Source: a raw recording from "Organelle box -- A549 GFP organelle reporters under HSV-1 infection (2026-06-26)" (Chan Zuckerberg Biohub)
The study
Live A549 human lung adenocarcinoma cells, each well carrying one GFP-tagged organelle marker, are left uninfected or infected with mCherry-tagged herpes simplex virus 1 (HSV-1) at MOI 3 and imaged on a spinning-disk confocal.

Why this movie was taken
It is one of 9 uninfected control fields for the ACTB marker, for comparison with 32 infected fields. No virus was added here. Top left: GFP-tagged ACTB (actin cytoskeleton), a maximum projection that may not span the cells' whole depth. Top right: label-free phase reconstructed from brightfield, one plane. Bottom left: the virus's mCherry channel, one plane. Bottom right: Hoechst (DNA), one plane. There are seven frames, at 0, 3, 6, 9, 12, 15 and 18 h after virus was added to the infected wells; cells can move, divide or detach unseen between them. Scale is 0.352 µm per pixel. Fluorescence is shown with gamma 0.7 and fixed contrast, and the brightest parts can saturate. Bleaching, drift and focus are not corrected. Fields of one well may overlap and are not independent replicates. The field was not chosen for what it shows.

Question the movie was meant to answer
How do the actin reporter, cell shape, nuclei and cell number behave over 18 h without virus?

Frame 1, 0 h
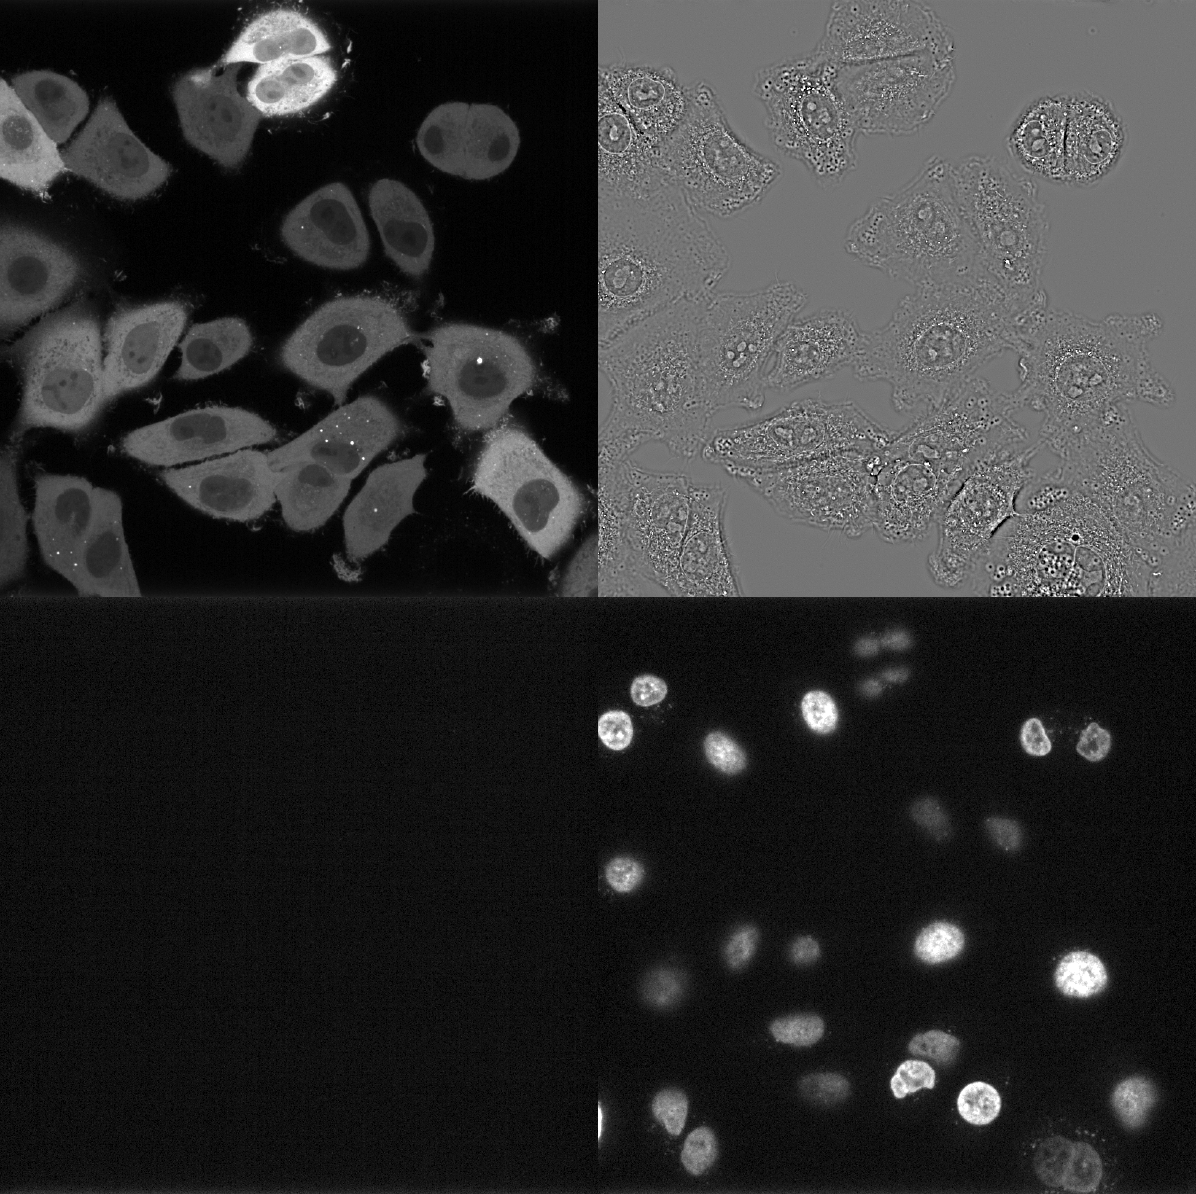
These A549 cells, a lung epithelial tumour line, spread as flat, loosely joined islands on the substrate. Actin cycles between soluble monomers and filaments, which push out lamellae and ruffles, brace cell contacts and, at division, drive rounding and cytokinesis. HSV-1 is known from other work to remodel this cytoskeleton and round cells up. This uninfected field asks how far actin, shape, nuclei and cell number drift on their own over 18 h, and the empty mCherry channel fits the absence of virus.

At the start the cells look healthy and adherent. ACTB-GFP fills the cytoplasm diffusely and is weaker in nuclei, suggesting that much of the tagged actin is soluble; stress fibres are not evident. Phase shows thin lamellae reaching well past the bright cell bodies, and small actin-rich tufts at these margins are probably ruffles. Some cells carry bright puncta, perhaps actin patches, vesicles or reporter aggregates. Expression varies widely: two neighbours with lobed or paired nuclei are very bright, whereas a large vacuolated cell at the lower edge has almost no reporter.

The culture is probably cycling: one compact, rounded pair, with a straight boundary between two separate nuclei, looks like recently divided daughters. Open substrate leaves room to migrate and proliferate.

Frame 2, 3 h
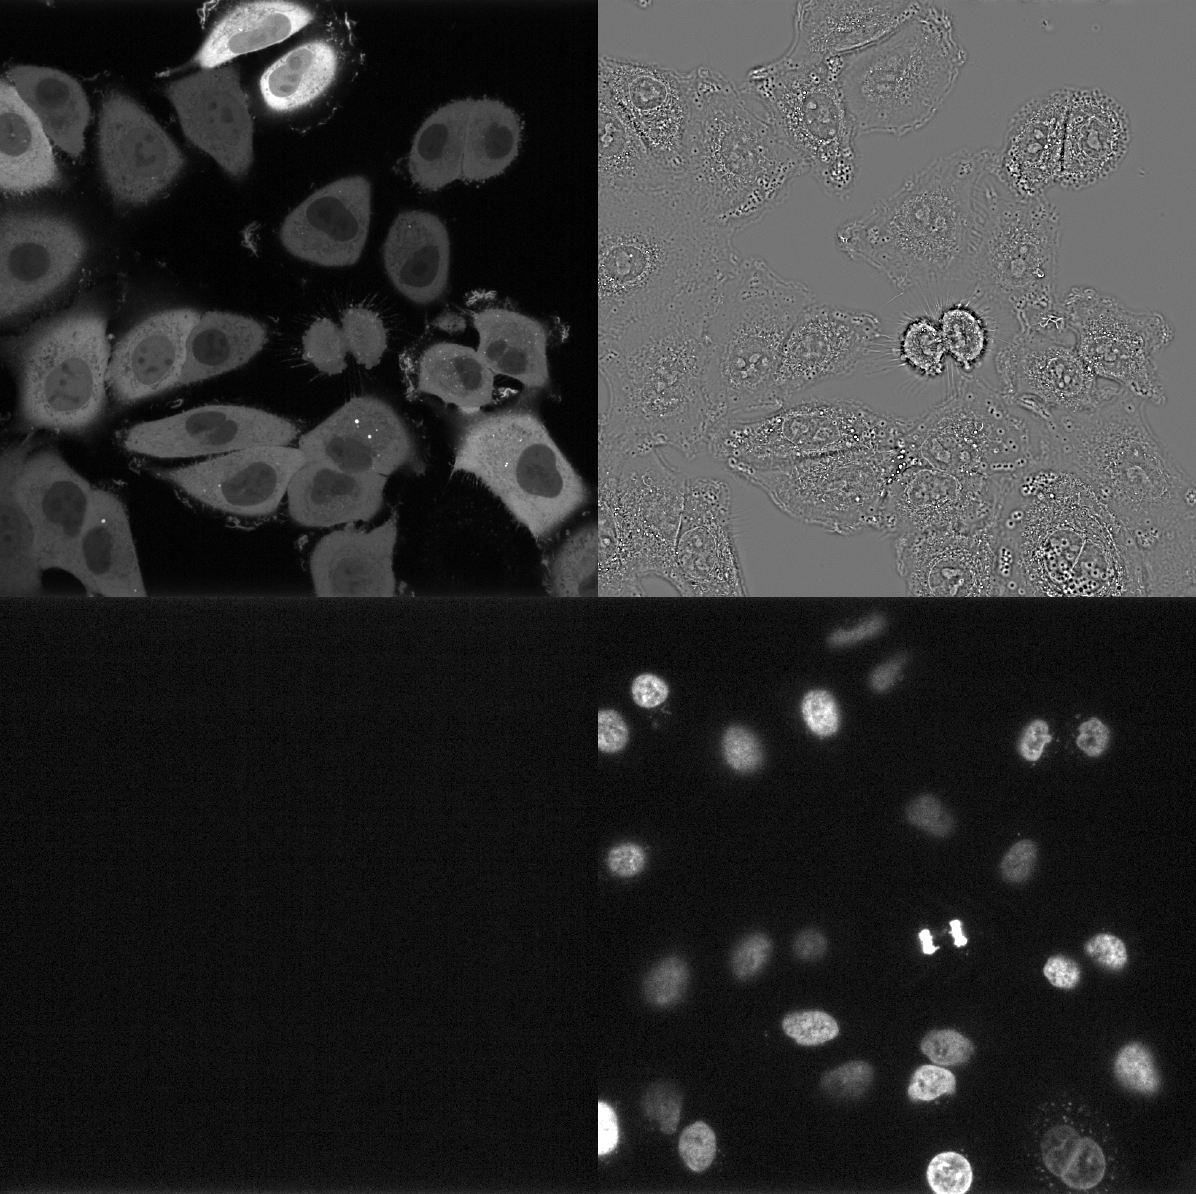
The culture is actively cycling: two neighbouring cells entered mitosis during this interval. At 0 h they had the largest, brightest Hoechst-stained nuclei among their neighbours, consistent with replicated DNA. One is now in late anaphase or telophase, with two compact chromatin plates and a deep furrow between rounded halves. Fine ACTB-positive fibres radiate from it, probably retraction fibres that keep it anchored and guide respreading. An actomyosin ring presumably drives the furrow, though no distinct band of ACTB is resolved. The other cell has already finished, leaving two smaller nuclei in adjacent daughters that are flattening out behind ruffled, actin-rich margins.

The compact pair from 0 h stays joined, with small protrusions now at its edge, so it is spreading slowly. The two strongest expressers have separated and elongated, each with one stretched nucleus, so their earlier paired look was probably lobing. Uninfected cells can therefore round up through mitosis alone.

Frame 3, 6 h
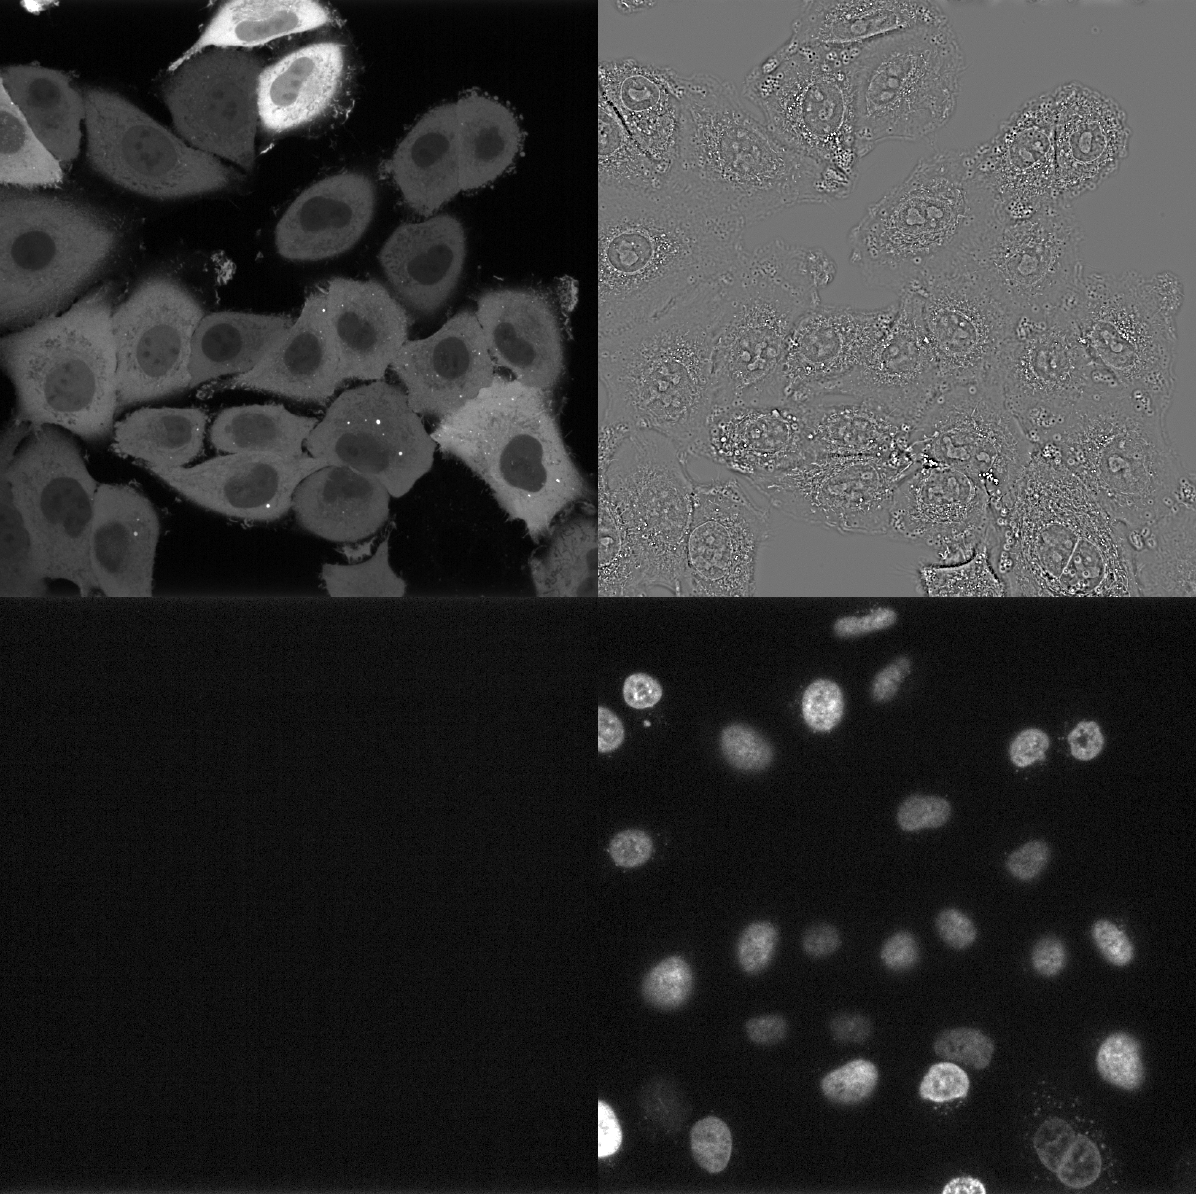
The daughters of the 3 h telophase cell have left mitosis and reattached as flat epithelial cells. The radiating fibres are gone, the nuclei are decondensed, and the pair now spans the gap between the islands to either side. Actin polymerisation at the margins probably drove this spreading along the retraction fibres, so mitotic rounding here reversed within 3 h. The earlier daughters beside them have also broadened, with quieter, less ruffled edges.

A third division happened unseen: the spindle-shaped cell below, which had one large nucleus, is now two smaller cells with separate, dimmer nuclei. That fits DNA halved between daughters, although focus could also dim them. Their similar ACTB-GFP levels suggest they inherited the reporter evenly.

Proliferation is filling open substrate, with no death visible. ACTB stays mostly diffuse, without obvious stress fibres, and the bright puncta persist in interphase cells. The compact pair remains joined but extends more lamella, while a cell at the lower border moves out, its ruffled edge still in view.

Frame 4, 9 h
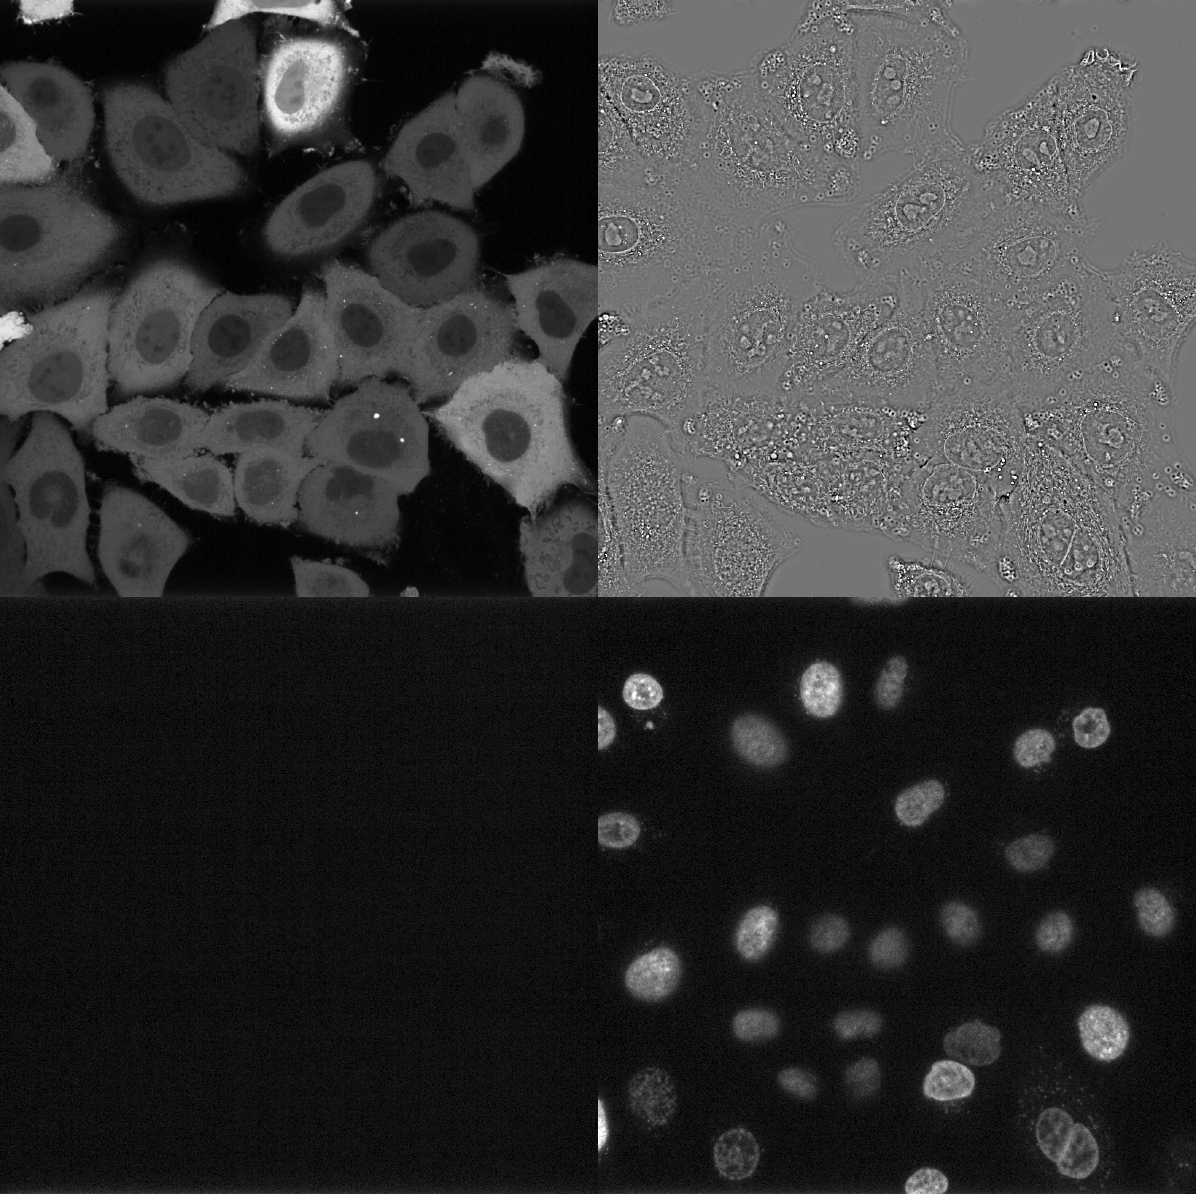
The culture keeps proliferating. In the cluster's lower row, the broad cell with a large, bright nucleus has divided unseen, and two smaller cells with dimmer nuclei now occupy its place. They are already flat and in contact with their neighbours, so rounding, cytokinesis and respreading all fitted within 3 h. The two daughters seen above them at 6 h now have more similar Hoechst signals, so focus probably explains part of their earlier difference.

The compact pair is polarising: it has lengthened toward open substrate behind a large, ACTB-rich ruffle, also visible in phase. Branched actin assembly presumably drives this, while the pair's contact holds. Another cell at the right of the cluster has moved outward and away from its neighbour, so its contact was looser.

The two lower-left cells have drawn apart, leaving a gap bridged by fine fibres, and their nuclei look granular, with nucleoli hard to find in phase. Loss of contact together with clumping chromatin suggests early prophase, although a focus change could also make the chromatin look granular. A very bright, ragged margin of another strong expresser now reaches over the left border; its body lies outside, so its health cannot be judged. Elsewhere ACTB stays mostly diffuse, and no death is evident.

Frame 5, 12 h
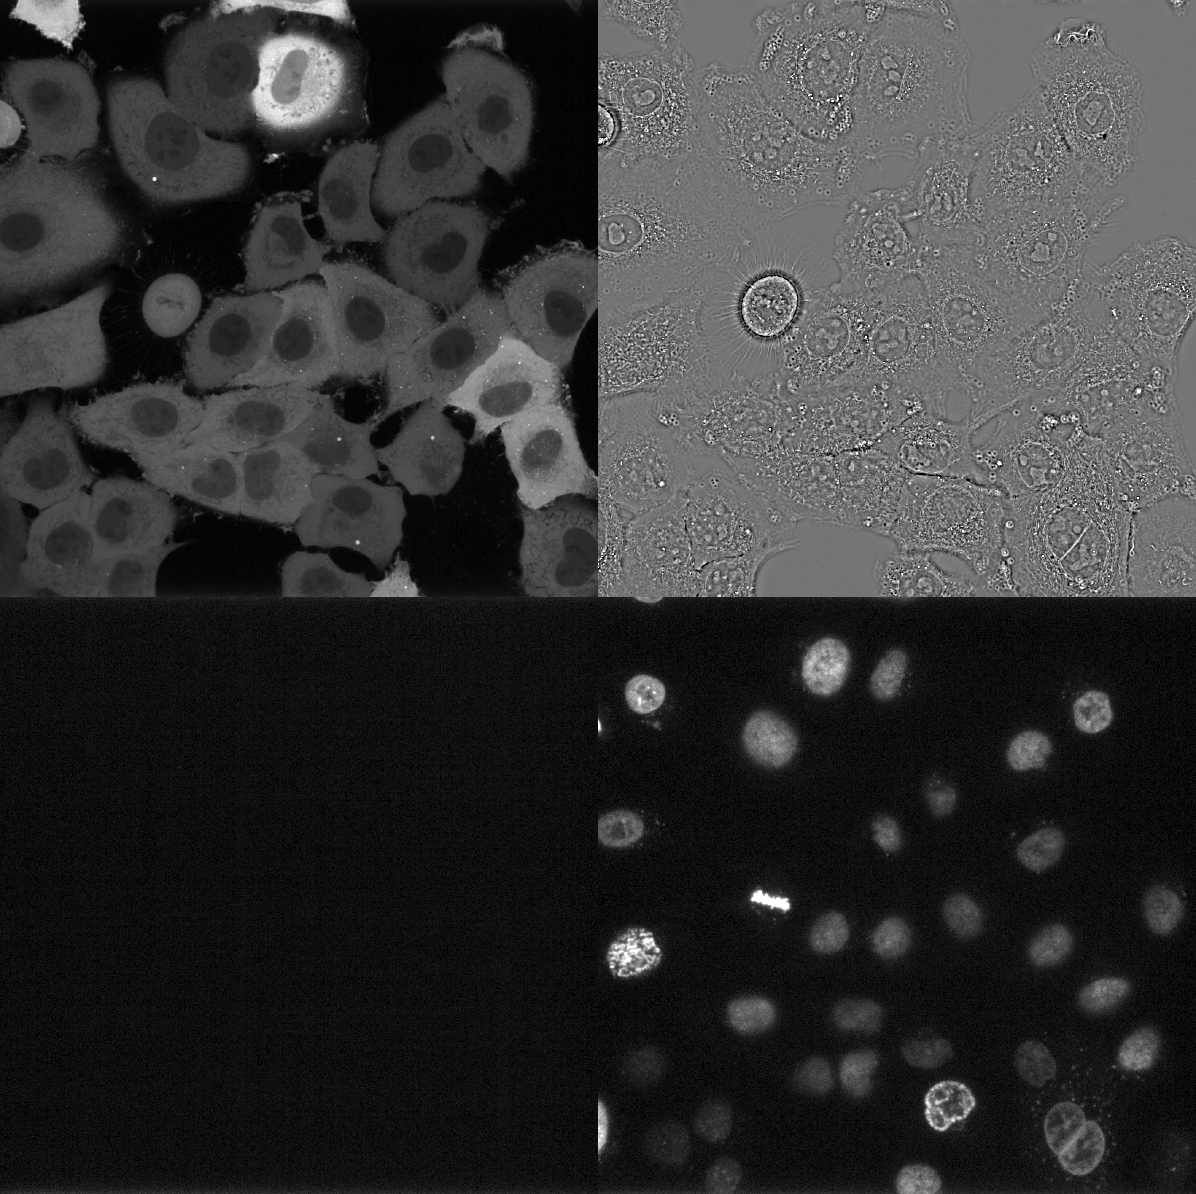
Division now dominates the field. Three cells probably divided unseen, each replaced by two smaller cells: the oval cell between the islands, the bright expresser at the cluster's right edge, and a neighbour carrying two bright puncta. Both daughters of the bright expresser remain bright, and the punctate cell's daughters carry one large punctum each, suggesting that soluble reporter and discrete bodies are both shared out. Four dim nuclei have replaced the two granular ones at lower left, favouring prophase over focus at 9 h.

Three more cells catch successive steps of mitotic entry. A lower-cluster cell has clumped chromatin but still excludes ACTB-GFP from its nucleus, as in prophase. The cell at the left is still flat, yet its chromatin is condensed and the reporter has evened out across the nuclear region, from about 0.6 to 0.9 of the surrounding cytoplasm, so its envelope has probably broken down. A third has rounded into metaphase with its chromosomes on a plate, reporter around the plate, and retraction fibres marking its former footprint. Condensation, and probably envelope breakdown, thus come before full rounding. A cell at the left edge has also rounded, perhaps for mitosis.

The compact pair spreads further, its ruffle still leading. No death is evident.

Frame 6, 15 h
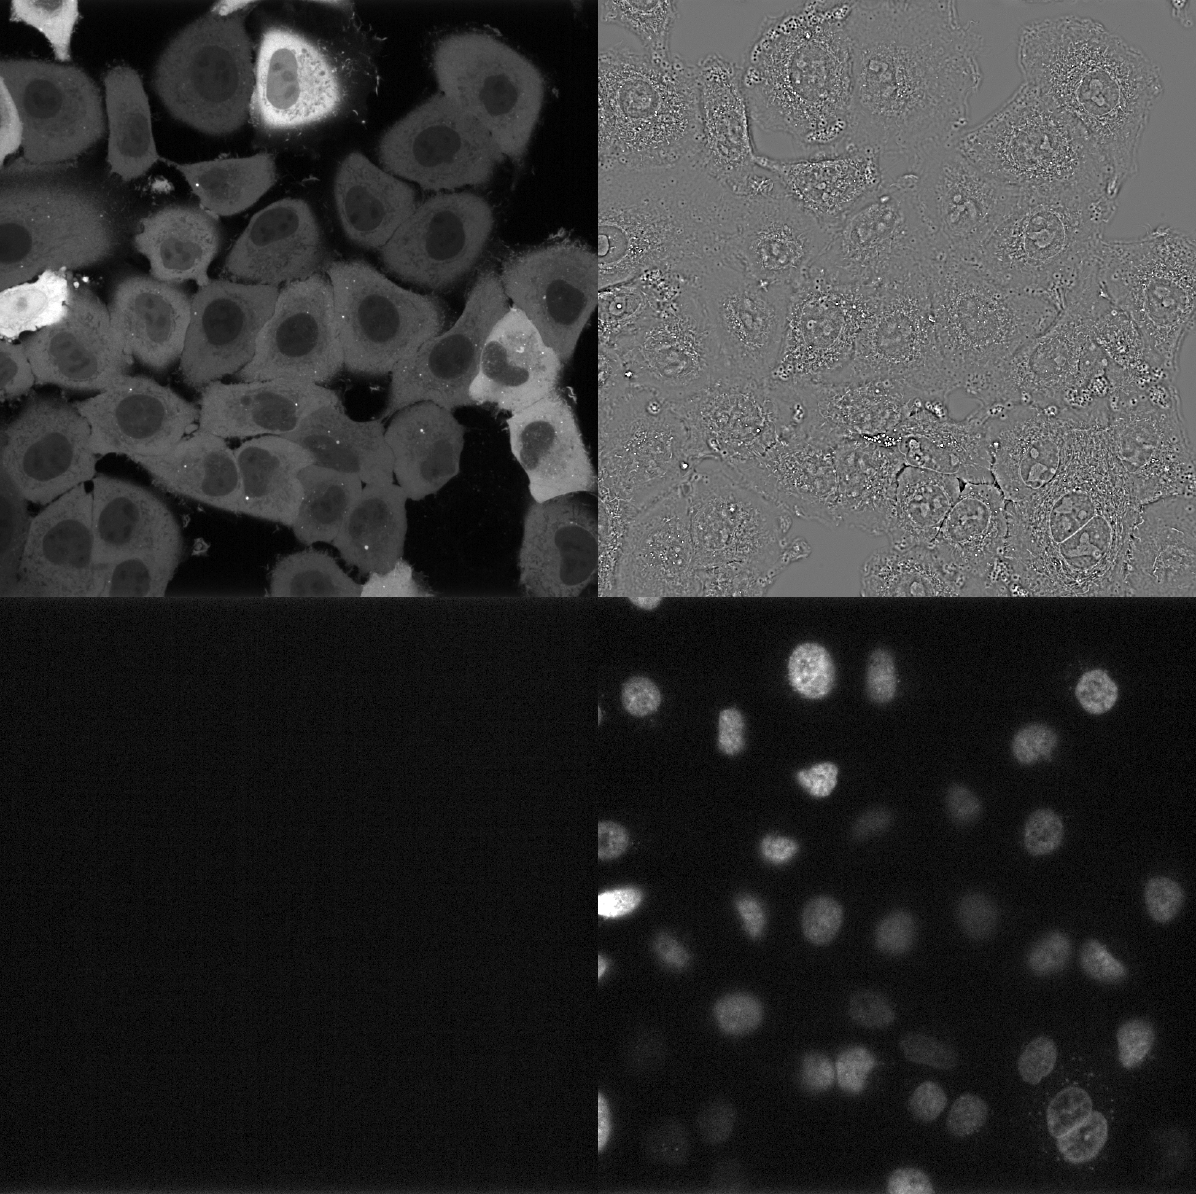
The mitotic wave is resolving into interphase epithelium. The 12 h metaphase cell has become two attached daughters with decondensed nuclei. The upper one still has a spiky, contracted outline, while the lower has flattened further. The early mitotic cell to the left of it has also probably divided, although one likely daughter is cut by the field edge. The cell that had rounded at the left edge has flattened again, though too little of it is in view to tell whether it divided.

Two more cells divided unseen: the large upper-left cell and the lower-cluster cell whose chromatin was clumped at 12 h, probably prophase. Each held one conspicuous ACTB-GFP punctum that now lies in only one daughter, whereas diffuse reporter is broadly similar in both, so single bodies cannot be shared evenly as soluble actin is.

The compact pair has lost its prominent leading ruffle but keeps a broad lamella, suggesting less vigorous protrusion. A strong expresser with small peripheral blebs has come in at the left edge, probably by migration; a similarly bright, ragged margin lay there at 9 h, so it may be the same cell. Its nucleus is partly out of view and already saturates in Hoechst, but is unfragmented, so death is not established. Elsewhere cells stay flat and actin stays mostly diffuse as contacts extend.

